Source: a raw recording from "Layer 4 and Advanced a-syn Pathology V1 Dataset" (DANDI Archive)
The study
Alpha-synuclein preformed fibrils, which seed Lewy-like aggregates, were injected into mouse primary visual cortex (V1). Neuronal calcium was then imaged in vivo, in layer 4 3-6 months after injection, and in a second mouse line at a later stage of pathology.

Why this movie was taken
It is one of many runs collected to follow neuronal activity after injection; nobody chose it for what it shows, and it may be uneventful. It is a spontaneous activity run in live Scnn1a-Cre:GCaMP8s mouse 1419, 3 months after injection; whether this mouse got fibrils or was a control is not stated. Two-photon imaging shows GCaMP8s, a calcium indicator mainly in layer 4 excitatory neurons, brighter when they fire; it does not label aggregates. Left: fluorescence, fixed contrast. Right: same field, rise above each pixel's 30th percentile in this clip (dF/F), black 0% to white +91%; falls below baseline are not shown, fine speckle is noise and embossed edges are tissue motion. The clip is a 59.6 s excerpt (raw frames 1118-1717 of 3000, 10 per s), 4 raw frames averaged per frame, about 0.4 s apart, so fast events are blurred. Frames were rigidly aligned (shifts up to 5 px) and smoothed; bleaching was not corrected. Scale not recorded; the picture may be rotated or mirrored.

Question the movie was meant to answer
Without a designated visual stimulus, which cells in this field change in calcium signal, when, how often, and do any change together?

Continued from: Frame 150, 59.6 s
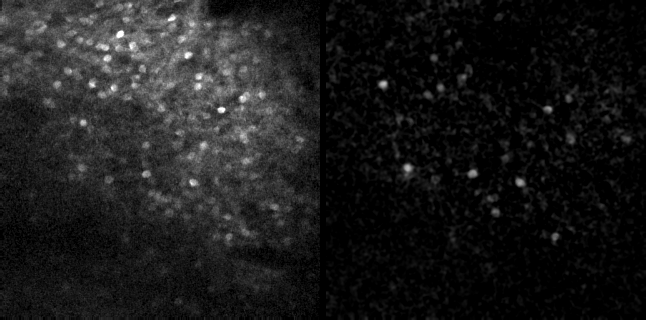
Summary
Layer 4 excitatory neurons receive thalamic input, excite one another and are held sparse by inhibition. Spiking lets calcium in and GCaMP8s brightens, then dims as calcium is cleared. For most of the minute, scattered neurons took turns. About a dozen were raised at 0.0 s and largely replaced by 7.6 s. Small overlapping groups followed at 17.2-19.6 s, and after a lull near 23 s a different set joined by 27.2 s. Some cells dimmed within about a second, while others stayed raised for several seconds, probably through repeated spiking.

From 33.2 s many more cells and the neuropil rose, but the fixed tissue pattern changed at the same moment, stayed changed to about 40 s and mostly returned by 43 s, without a matching sideways shift. The imaged plane therefore probably moved; axial shifts of several microns are known in awake mice (PMC7318612). Some somata that stayed bright then may only have come into focus, and a bright one dimmed below baseline. Others, including a mid-field neuron at 36.0 s, changed independently of the displacement and probably fired. Few cells remained by 45.6 s. About seven started together at 46.8 s, and three strong bouts overlapped at 50.0-50.8 s. A few cells were still active at 59.6 s.

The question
Partly answered. About 95 somata changed clearly, mostly in and near the densely labelled band. Each had 1 to 6 bouts in the minute (median 2), usually lasting 0.8-7.4 s (median 2.4 s); bouts at 33.2-42 s include focus changes. Some recurred: one mid-field neuron was raised at 0.0 and 36.0 s, another at 27.2 and 59.6 s. Before 33 s and after 43 s, the number of cells raised together did not exceed that expected from independently time-shifted traces. The same test detects this clip's wide rise and synchrony in this mouse's grating run. The best hint of common input is the seven starts at 46.8 s, more than chance gave; three cells overlapping at 53.2 and again near 56.0 s is weaker. The widest rise, from 33.2 to about 42 s, is confounded by displacement. Field-wide synchrony is not shown, nor any effect of alpha-synuclein.

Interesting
1. A loose group may recur. Six neurons raised at 27.2 s are raised again at 59.6 s, against about two expected from independent time shifts. They could share input or local connections. Confidence is low: the pair of times was chosen after looking, about a hundred other distant pairs of moments match better, and some of these cells are active much of the time. Test all 3000 frames against time-shifted traces, with an axial-motion estimate from a structural marker.

2. Calcium in some neurons stays high for many seconds: the band cell that rose at 48.4 s is still raised at 59.6 s. This could mean sustained spiking or slow calcium clearance. Prolonged elevation is fairly certain, since it outlasts the weak structural shift at 48.4-50.8 s; its cause is not. Simultaneous cell-attached recording would separate them, and fibril and control mice could then be compared.

3. Bright raw fluorescence does not predict activity. The brightest upper neuron shows little dF/F at 27.2 and 59.6 s but fired strongly at other times, and its raw signal is clipped. Another bright upper band neuron stays below 20% dF/F throughout. It may be tonically active, calcium-loaded or heavily expressing indicator; the percentile baseline would hide steady activity. Lifetime or ratiometric calcium imaging, then aggregate staining of the same cell, could distinguish these.

